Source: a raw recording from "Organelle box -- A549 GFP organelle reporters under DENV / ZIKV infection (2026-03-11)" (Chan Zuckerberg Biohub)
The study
Live A549 human lung adenocarcinoma cells, each well carrying one GFP-tagged organelle marker, were imaged in 3D every 6 h on a spinning-disk confocal in two uninfected wells, a dengue-infected well and a Zika-infected well. The collection allows organelles to be compared with and without infection.

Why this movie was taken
It is one uninfected control field, from well A3, one of 17 control fields with this marker; 9 dengue and 9 Zika fields share its layout and fixed contrast. It was not selected for any event. Left: GFP-tagged PNPLA2, a marker for lipid droplets, as a maximum projection that may not span the whole cell depth (gamma 0.7; the brightest parts can saturate). Right: label-free phase, one plane, of the same field. Scale 0.353 µm per pixel. There are only 4 frames, at 0, 6, 12 and 18 h after the first; in infected wells filming began a few hours after virus was added. Cells can move, divide or detach unseen between frames. Bleaching, drift and focus are uncorrected, and fields of one well may overlap.

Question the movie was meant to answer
Without virus, how do the PNPLA2 signal and the cells' number, shape and position compare across 18 h, and what changes, if any, occur?

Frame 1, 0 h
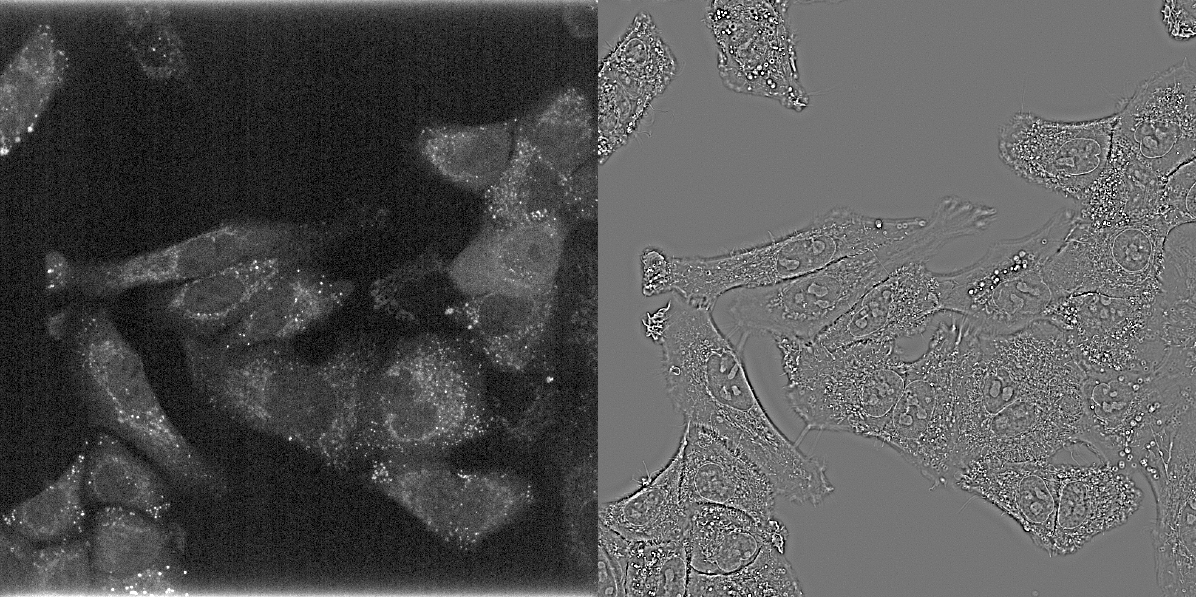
These are A549 cells, a lung adenocarcinoma line with alveolar type II-like features, growing without virus. PNPLA2 (ATGL) is the lipase that starts triglyceride breakdown: it acts on lipid droplet surfaces, is stimulated there by ABHD5, and releases fatty acids for mitochondria, membranes and signalling. Because flaviviruses are known to exploit host lipids, this control asks how much marker and cells vary on their own over 18 h.

At the start, the cells form a subconfluent, adherent patchwork of roughly two dozen, including those cut off by the field edge. They look healthy and in interphase: flat, with intact nuclei and clear nucleoli in phase, and none obviously rounded for mitosis. Elongated cells extending ruffled, fan-like edges into free space are probably migrating.

PNPLA2 lies in small puncta, scattered or clustered beside nuclei and near cell margins, over a diffuse cytoplasmic haze. That fits a droplet-bound pool alongside an unbound or membrane pool, though the marker alone cannot prove each punctum is a droplet. Neighbours differ: one cell is mostly hazy, others densely punctate. A cell packed with large refractile vesicles carries only faint, lacy signal there, so phase granules do not simply equal PNPLA2-rich droplets. Lipase activity is not reported.

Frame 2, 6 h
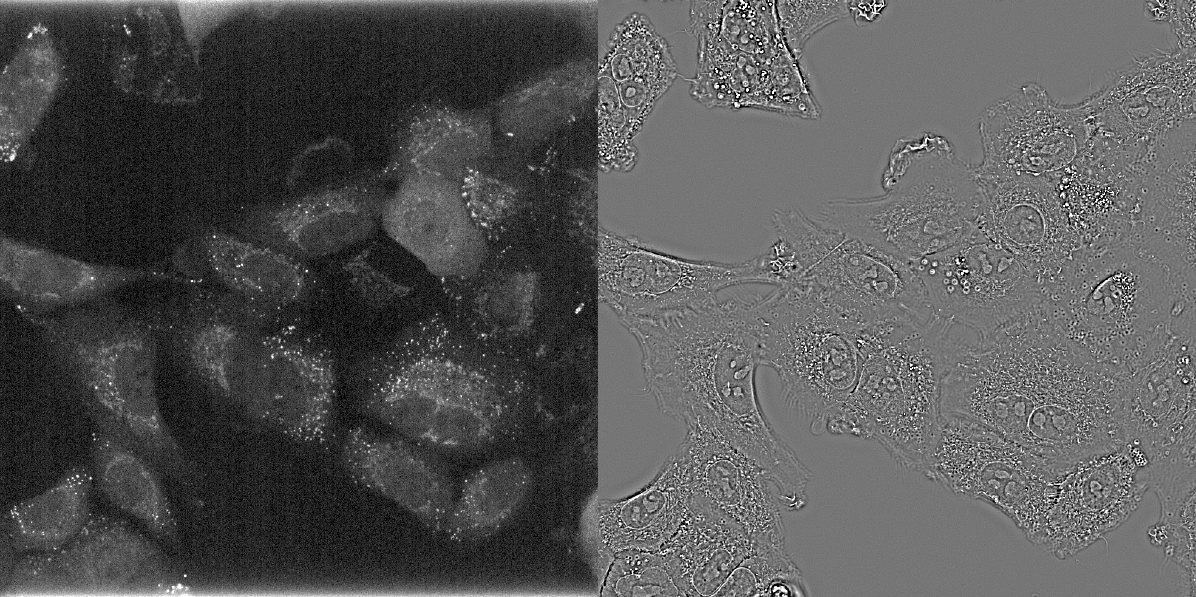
The uninfected cells are mainly crawling, spreading and rearranging, and cover about 71% of the field instead of 62%. The elongated group has separated: one cell, probably from this group, now reaches the field edge trailing a long, thin tail, while another raises a curved, thick ruffle into free space. This fits actin-driven protrusion with slower rear release. The ruffle's faint outline in the GFP view is probably diffuse PNPLA2 in a thick fold, not a row of droplets.

Differences in PNPLA2 between cells persist, but average signal over cell area is about 15 to 20% lower. The hazy cell has not dimmed, so uniform bleaching alone is unlikely; spreading or new cells may contribute. That cell has moved nearly 40 µm and become compact, yet remains hazy, perhaps reflecting expression or few droplets. Other bright, hazy cells now touch the field edge.

The vesicle-filled cell stays faint and lacy. The large cell with two nuclei keeps abundant puncta, slightly further out. Beside the hazy cell, a granular cell carries a dense cluster; it may be the granular, punctate neighbour already touching it at the start.

A small refractile body with bright signal appears at the lower edge. Cells crossing the field edge make the count unreliable, and no division is directly visible.

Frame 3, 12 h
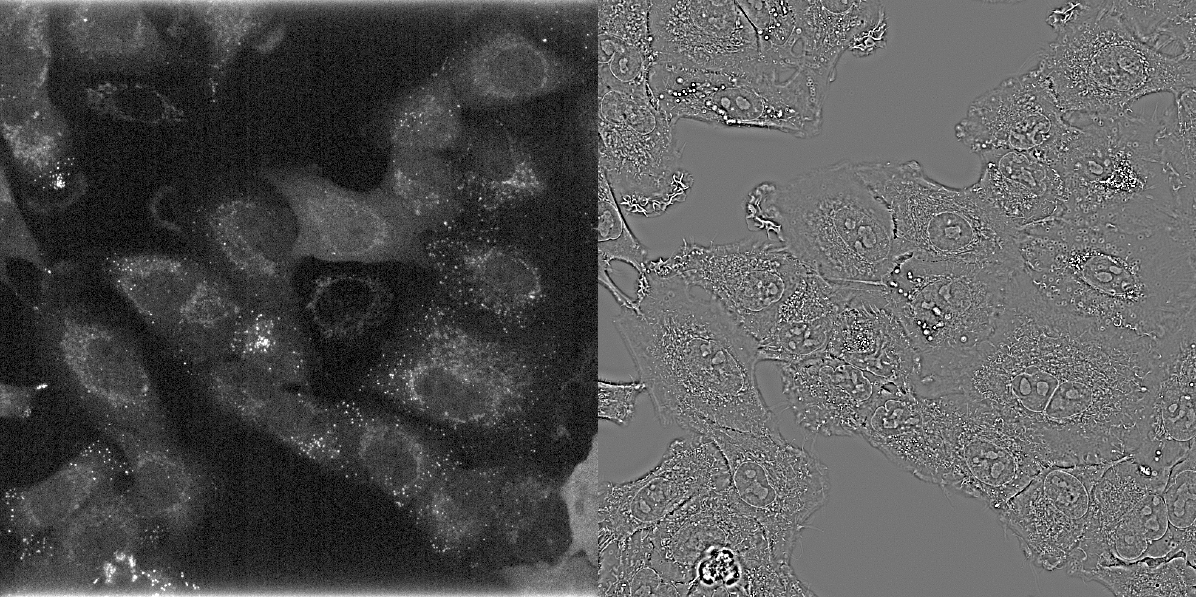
The uninfected cells keep migrating and closing ranks, covering about 83% of the field, with little field-wide change in PNPLA2 since 6 h. The ruffling cell, followed as the hazy cell's neighbour, has moved some 25 µm sideways to the way its ruffle faced at 6 h. The ruffle now leads in the new direction, so the cell has probably turned its front rather than simply kept its polarity. The hazy cell moved about as far alongside it. A second cell, with a very bright PNPLA2 cluster, raises a similar ruffle into the same gap.

The hazy cell has spread into an angular shape yet stays mostly diffuse, supporting a lasting difference in PNPLA2 pool or expression. The very bright hazy cell at the field edge, already touching it at 6 h, has pushed further in.

Two vesicle-bearing cells carry lacy signal around their nuclei with few puncta, perhaps PNPLA2 on ER-like membranes, and lack diffuse haze. The binucleate cell keeps its puncta, while the granular cell's cluster has gathered to one side of its nucleus.

Small cells now crowd the central sheet, one with a very bright cluster; division or convergence could explain this. The refractile material at the lower edge now shows as a lobed body about 14 µm across with bright signal, perhaps a dying cell or debris, since no mitotic chromosomes are visible.

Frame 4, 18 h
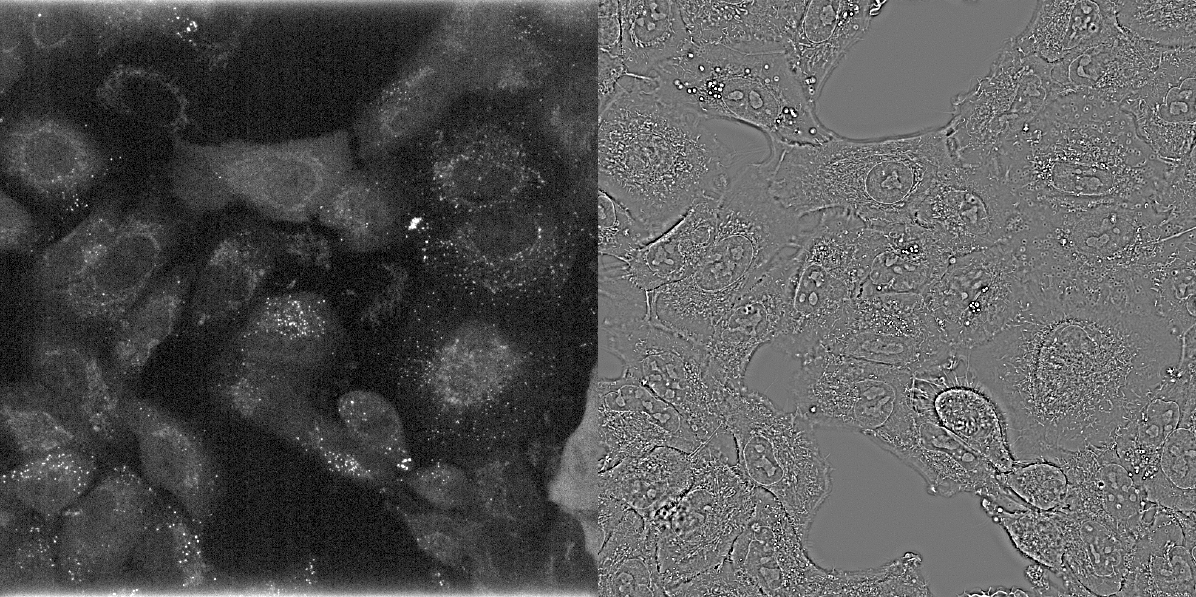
The uninfected cells keep closing gaps and now cover about 90% of the field, while PNPLA2 changes cell by cell rather than across the field. The hazy cell has stretched across open space to meet a vesicle-bearing cell and stays mostly diffuse through another move. The curved ruffles are gone where cells have met, perhaps through contact inhibition; a new one now leads into the lower gap.

Two neighbouring vesicle-bearing cells show faint, lacy PNPLA2 where one stood before, each with its own small group of vesicles, perhaps daughters inheriting its state. Nearby, a smooth, raised cell adjoins a smaller compact one. They could be respreading after division, or one could be rounding or detaching; no mitotic chromosomes are visible.

The brightest central cluster has probably loosened into separate puncta, consistent with droplet redistribution. The granular cell's one-sided cluster has given way to puncta around its nucleus. A very bright, compact spot has appeared between it and the hazy cell; whether this is packed droplets or debris is unclear. In the large binucleate cell, the haze and fine signal have drawn over the centre while separate puncta remain scattered far out; its nuclei are no longer distinct, perhaps from doming or focus. The lobed refractile body is no longer recognisable, though granular material lies nearby; it may have detached or been engulfed.

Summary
PNPLA2 (ATGL) cuts fatty acids from triglyceride at droplet surfaces; the marker reports where the lipase sits, not its activity. These uninfected A549 cells crawl, spread and join neighbours while keeping most PNPLA2 either in puncta, probably including droplets, or in a diffuse pool.

At 0 h, roughly two dozen flat interphase cells formed an open patchwork covering about 62% of the field. By 6 h, elongated cells had separated, and one raised a curved ruffle; by 12 h it had probably turned its front and moved some 25 µm alongside the hazy cell. By 12–18 h, cells crowded the middle and bridged open space, making a more continuous sheet. The likely same hazy cell stayed diffuse through compact, angular and stretched shapes, so its pool does not simply follow shape. Puncta rearranged elsewhere: one bright central cluster at 12 h had probably dispersed by 18 h, and the granular cell's one-sided cluster became a ring around its nucleus.

The bright, refractile material at the lower edge at 12 h may have begun earlier, since a similar body and bright spots were there at 6 h. Some vesicular material remains nearby at 18 h, perhaps its remnant.

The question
Partly. From 0 to 18 h, visible nuclei rise from about 27 to about 40, including edge-cut cells, and cover grows from about 62 to 90%. Division and immigration cannot be separated, and no mitosis is visible. Shapes and positions change at every interval; most cells stay flat, with smooth, raised or compact cells near the lower gap at 18 h. Average PNPLA2 signal over cell area falls by about a fifth, mostly by 6 h, and puncta per area fall too. Three other control fields also decline, so this is not peculiar to this field. The hazy cell did not dim by 6 h, so spreading and changing cell membership may contribute; bleaching or focus cannot be excluded. Within cells, clusters form or loosen and puncta spread or gather. A virus effect should therefore exceed this normal drift and variation across all 17 controls.

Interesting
1. Cells with large refractile vesicles carry faint, lacy PNPLA2 without obvious bright rings around the vesicles (0–18 h), and the signal over their nuclei is no brighter than cell-free ground. They may simply express little tagged protein. The vesicles could be lamellar bodies, endolysosomes or droplets poor in PNPLA2. The mismatch is moderately certain, vesicle identity unknown. Neutral-lipid dye with PLIN2, ABCA3 and LAMP1 staining, and a GFP level per cell, would separate these.

2. Hazy cells seem to form a distinct state: bright and diffuse. Signal over the followed cell's nucleus is about 80% of that in its cytoplasm, no higher a ratio than in ordinary neighbours, so it gives no special sign of nuclear entry. High expression, few droplets or cleaved free GFP could explain the haze. Persistence is fairly certain, cause low. Check single z-planes, a GFP blot and sorted clones, then feed oleate to see whether droplets recruit the haze.

3. The binucleate cell's haze and fine signal draw over its centre at 18 h, when its nuclei are indistinct, while separate puncta stay about 20 µm out. Bulk inward droplet movement is therefore unlikely; the cell may be doming, entering mitosis, or seen at another focus. Confidence is low. Image every 10 min in full z-stacks with DNA and microtubule labels.

